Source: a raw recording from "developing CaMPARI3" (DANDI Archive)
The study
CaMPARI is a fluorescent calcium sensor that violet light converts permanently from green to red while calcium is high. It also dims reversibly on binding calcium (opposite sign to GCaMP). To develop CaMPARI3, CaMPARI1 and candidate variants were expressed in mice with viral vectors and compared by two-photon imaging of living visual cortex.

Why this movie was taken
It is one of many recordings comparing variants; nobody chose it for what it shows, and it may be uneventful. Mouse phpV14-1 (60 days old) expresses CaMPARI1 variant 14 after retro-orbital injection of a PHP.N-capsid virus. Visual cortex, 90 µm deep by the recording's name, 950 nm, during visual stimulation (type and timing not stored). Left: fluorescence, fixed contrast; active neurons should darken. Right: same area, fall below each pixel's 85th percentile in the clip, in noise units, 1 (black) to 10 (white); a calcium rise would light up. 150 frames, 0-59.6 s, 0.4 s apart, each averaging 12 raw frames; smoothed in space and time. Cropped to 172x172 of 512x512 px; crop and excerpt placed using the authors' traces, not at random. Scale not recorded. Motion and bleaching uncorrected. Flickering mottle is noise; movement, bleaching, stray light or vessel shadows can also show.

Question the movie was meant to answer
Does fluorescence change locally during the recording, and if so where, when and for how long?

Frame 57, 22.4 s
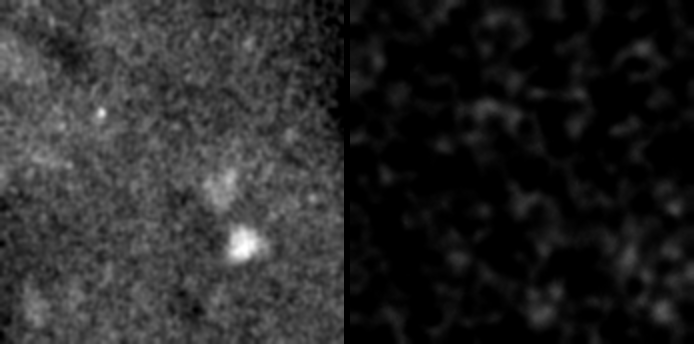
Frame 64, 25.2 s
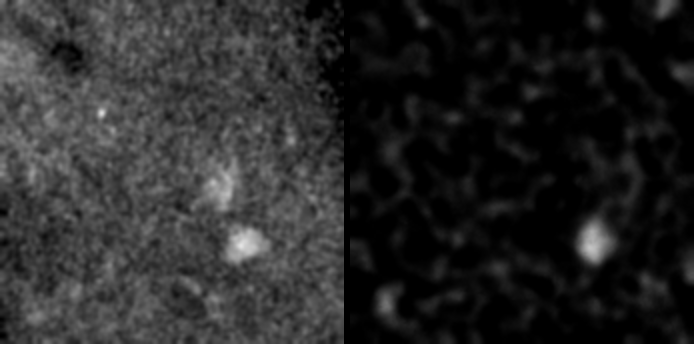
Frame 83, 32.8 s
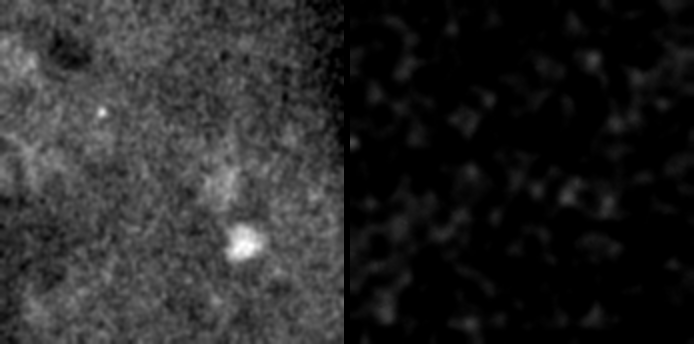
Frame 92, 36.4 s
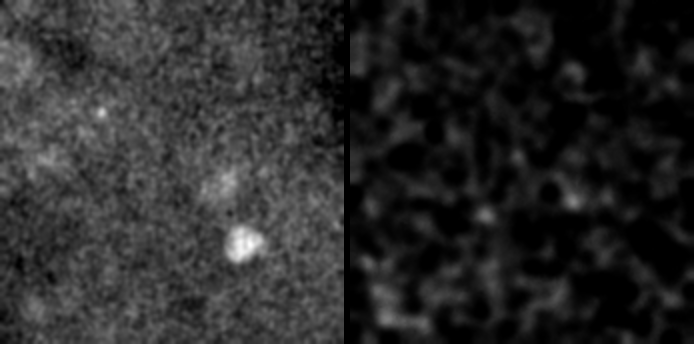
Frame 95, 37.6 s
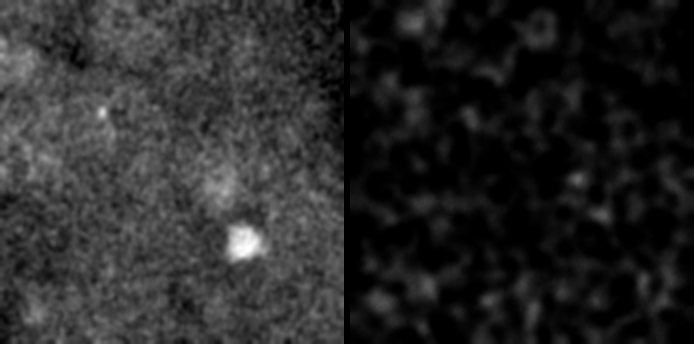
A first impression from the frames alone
One large, body-filling, reversible dimming of a single soma. Seen: the soma is spared until about 23.2 s, darkens from about 24 s, peaks near 26.0 s at about 14% of raw fluorescence (nearly 40% of its excess over the surroundings), and is almost recovered by 30.4 s. It keeps its position and width. Neuropil falls by only about 1% and the paler neighbour shows no loss filling its body. Known: calcium binding dims CaMPARI reversibly. Inference: a sustained burst of spikes is likelier than movement alone. Caveats: it is a single event, the stimulus timing is unknown, and some tissue changed section near 25.2 s.

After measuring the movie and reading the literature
One brain cell briefly dims, as sensor predicts
One nerve cell in a living mouse's visual cortex dimmed evenly for about three seconds and recovered while its surroundings stayed the same, which is what this sensor is built to do when a cell's calcium rises.

One of six bright structures in this clip dims clearly and recovers. What is not tested comes first: there is no depth stack, calcium-insensitive channel, spike recording or stimulus time, so calcium is an inference and a burst of spikes or a visual response is not shown.

The bright neuron's excess over its surroundings falls from 152-171 to about 102 at 26.0 s and is near 161 at 30.0 s. That is 13-15% of raw light and 33-39% of its excess; the larger figures come from comparing with a brief bright moment at 21-23 s. The decline starts near 22.4 s. The change, -51.7, compares with a spread of 4.1 and a minimum of -16.9 in 8,364 overlapping disc windows.

Movement is the main rival. The loss has one ratio, about 0.69, from centre to edge, with unchanged outline and position. Sideways shift is at most 0.25 px; about 6 would be needed, and blur would brighten the skirt. Neighbour, ring and a sharp spot do not follow. A drift template taken outside the soma reads +0.68 late in the clip, so it works, and -0.04 in the dip. Against this reading, drift is already +0.21 just as the dip ends, the soma's resting level later rises while the neighbour dims, and smaller troughs occur at 9.2 and 32.0 s. An axial shift affecting this one cell keeps about 8%.

Averaging 12 frames and smoothing cannot make a dip of about 3 s, and display clipping only shrinks it. The clip was chosen for its dip, so finding one is expected.

A clean reversible dip recurs in 2 of 5 other clips, both variant 14 in another mouse, once reaching about half of the excess. A looser test passes 6 of 40 candidates, including one in variant 18 and a marginal one in variant 9, but the remaining four coincide with surround changes or are marginal. No claim is made that the effect is specific to variant 14.

The best explanation is a calcium rise in one neuron, about 88%. This is the sensor's designed behaviour. PMC9871923, opened, imaged CaMPARI1 in mouse visual cortex at the same wavelength and frame rate and reported fluorescence decreases in some neurons, with a median peak response of -0.105 and example traces captioned in Figure 4A. What remains is only the variant, the route of the virus and one cell. No CaMPARI3 paper was found. The observation is sound, the explanation ordinary, and the novelty low.

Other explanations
1. Axial (focus) movement, about 8%. For: section drift is measurable from about 29.6 s and grows, with soma and neighbour moving in opposite directions. Against: drift score -0.04 in the dip, steady neighbour and spot, and blur giving 0.6 at the centre would raise the skirt to about 1.6 times, which is not seen. A shift affecting this cell alone, or in the direction opposite to the later drift, is not strictly excluded without a stack.
2. Sideways movement, under 1%: about 6 px needed, at most 0.25 px measured.
3. Vessel shadow, stray light, bleaching, about 1%: confined to one soma, reversible, ring unchanged.
4. Noise, averaging or display, under 1%: far outside two nulls.
5. pH or metabolic quenching inside this cell, about 2%: not testable here.

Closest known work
PMC9871923 (opened), nearest: green CaMPARI1 imaged dynamically in mouse V1 at 950 nm, 512x512, 30 frames/s, with drifting gratings. It reports fluorescence decreases in some neurons, treats CaMPARI as a negative GECI, captions example traces in Fig. 4A (figure not seen), and gives a median peak response of -0.105. Same: sensor family, region, wavelength, frame rate, sign, similar size (13-15% raw). Differs: CaMPARI1 by local injection, known stimulus, many cells; here variant 14, systemic PHP.N virus, unknown stimulus, one cell. Left as new: only that variant 14 does this too.
PMC6202339 (opened): CaMPARI2 in V1 with fluorescence traces of tuned cells; different variant.
PMC10570384 (opened): PHP.N-delivered CaMPARI2 and a mention of CaMPARI's dynamic recording; no matching event in the passages read.
PMC7318612 (abstract only): z-motion correction, relevant to the rival.

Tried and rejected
Masked registration, simulated shift and blur, disc null, neighbour and spot as sentinels. Whole-texture correlation was too weak to judge focus (about 0.89 against 0.91, early against late), so a drift-template projection with the late drift as positive control was added. Synchronous dimming of the lower-left cell rejected: 26% of early windows as low, correlation 0.20. My first statement that variants 18 and 9 show nothing was too strong: one candidate in each passes the looser test, but the first coincides with a step in the surround of that clip and the second is marginal. No CaMPARI3 paper found.
Processing: the clip averages 12 raw frames with 0.4 s smoothing. This broadens fast events and could hide quick jitter, but jitter averages to a blur, which the radial test argues against; it cannot create a dip lasting about 3 s. The display clips the brightest soma pixels, which hides part of the dip. The clip was picked for its dip, so presence is expected and no rate follows; no projection was used.

